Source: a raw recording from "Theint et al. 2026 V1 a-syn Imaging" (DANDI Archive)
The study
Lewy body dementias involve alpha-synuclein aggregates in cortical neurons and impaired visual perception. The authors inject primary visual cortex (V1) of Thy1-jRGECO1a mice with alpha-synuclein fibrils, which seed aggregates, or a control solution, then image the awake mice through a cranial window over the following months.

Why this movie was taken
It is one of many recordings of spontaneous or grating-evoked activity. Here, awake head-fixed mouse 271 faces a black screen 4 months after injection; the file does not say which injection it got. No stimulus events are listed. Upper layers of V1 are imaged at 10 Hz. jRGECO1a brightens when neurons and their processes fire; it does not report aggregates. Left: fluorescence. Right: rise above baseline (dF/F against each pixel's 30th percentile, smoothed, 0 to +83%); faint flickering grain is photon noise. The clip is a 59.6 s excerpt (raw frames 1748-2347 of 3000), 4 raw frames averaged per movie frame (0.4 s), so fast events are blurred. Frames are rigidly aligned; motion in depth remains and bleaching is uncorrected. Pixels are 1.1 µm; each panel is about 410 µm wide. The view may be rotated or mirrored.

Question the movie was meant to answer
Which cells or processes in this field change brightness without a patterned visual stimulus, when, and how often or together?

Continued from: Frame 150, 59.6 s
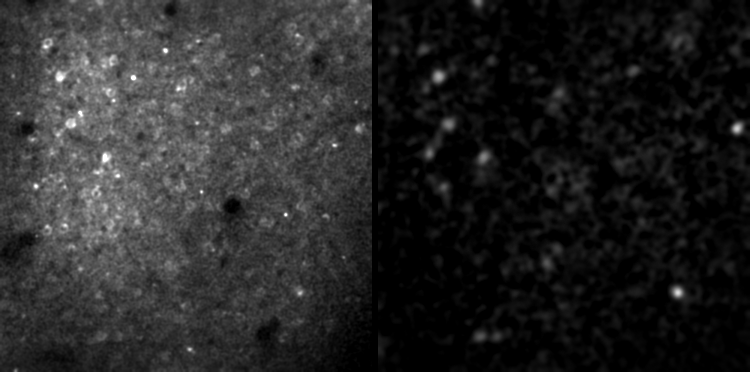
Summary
Pyramidal neurons in upper V1 admit calcium when they spike, which brightens jRGECO1a, and the signal fades fast as calcium is cleared (half-decay 110-180 ms in Thy1-jRGECO1a lines under anesthesia; PMC6181368). In this awake mouse, firing is sparse: small, changing sets of somata brighten, usually for one 0.4 s frame and sometimes for a second or more, while most neurons stay near baseline. Single neurons or small sets reach the top of the dF/F range in turn, for example at 2.8-3.2, 9.2-10.0, 14.4-14.8, 19.2-19.6, 34.8, 42.4, 47.2 and 50.8-51.2 s, and several cells re-engage repeatedly. Neuropil rises with scattered somata, about 4-7% at 9.6-10.0, 14.0, 17.6, 19.2, 24.0, 33.2, 42.4, 43.6 and 58.4 s, and most strongly at 49.2-49.6 s (about 12%), when the rise starts on one side of the field and covers it all within about a second. Brief lulls of about 5-13% affect the whole field at 7.6-8.0, 12.4, 16.8-17.2, 24.4, 38.0, 40.8-41.6, 45.2, 48.0, 52.0-52.4 and 53.2 s. Rings and puncta keep their places and contrast throughout, so these changes are mostly activity; small depth shifts cannot be fully excluded.

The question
Largely answered for this clip. Scattered somata, a few adjoining processes and diffuse neuropil change brightness without a patterned stimulus. About 220 local rises of more than 40% above the field occur at about 110 positions in 59.6 s. About 70% last a single frame, and typically two cells, at most nine, are active at once. Roughly half the positions are active more than once, the busiest eight times. Onsets cluster slightly more than expected by chance and more cells are active when the neuropil is high, so co-activation is real but loose. The nearest thing to a field-wide event is the weak rise of dozens of cells at 49.6 s. Order within 0.4 s, spike counts and the drive behind these rises are not resolved. The clip cannot show any effect of alpha-synuclein, since the injection is unknown.

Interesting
1. Some neurons fire strong bouts again and again. One bursts at 9.2-10.0, 34.4-35.2 and 58.8-59.6 s with the same process lit each time; another flares at 10.0, 14.0, 17.6, 47.2, 52.8 and 57.2 s. They may belong to a more excitable or better-connected subset. Confidence is high that the cells are the same, low on the cause. Test with traces from the full recording and repeat sessions.

2. The diffuse glow falls 5-13% in dips of one to three frames while puncta keep their contrast. A loss of light, focus or transparency should dim or blur puncta too, so a lull in neuropil calcium is favoured, often flanked by a rebound. Similar dips occur in another recording of this mouse. Confidence is moderate. Test with pupil and movement tracking and an activity-independent fluorophore.

3. Brilliant puncta stay steady while active somata come and go. They are probably jRGECO1a accumulated in lysosomes, a known feature of this indicator (PMC4846379, PMC6181368), rather than evidence of aggregates. Confidence is high in their persistence, moderate in their identity. Test with lysosomal staining, spectral imaging and later histology for lipofuscin and aggregates.

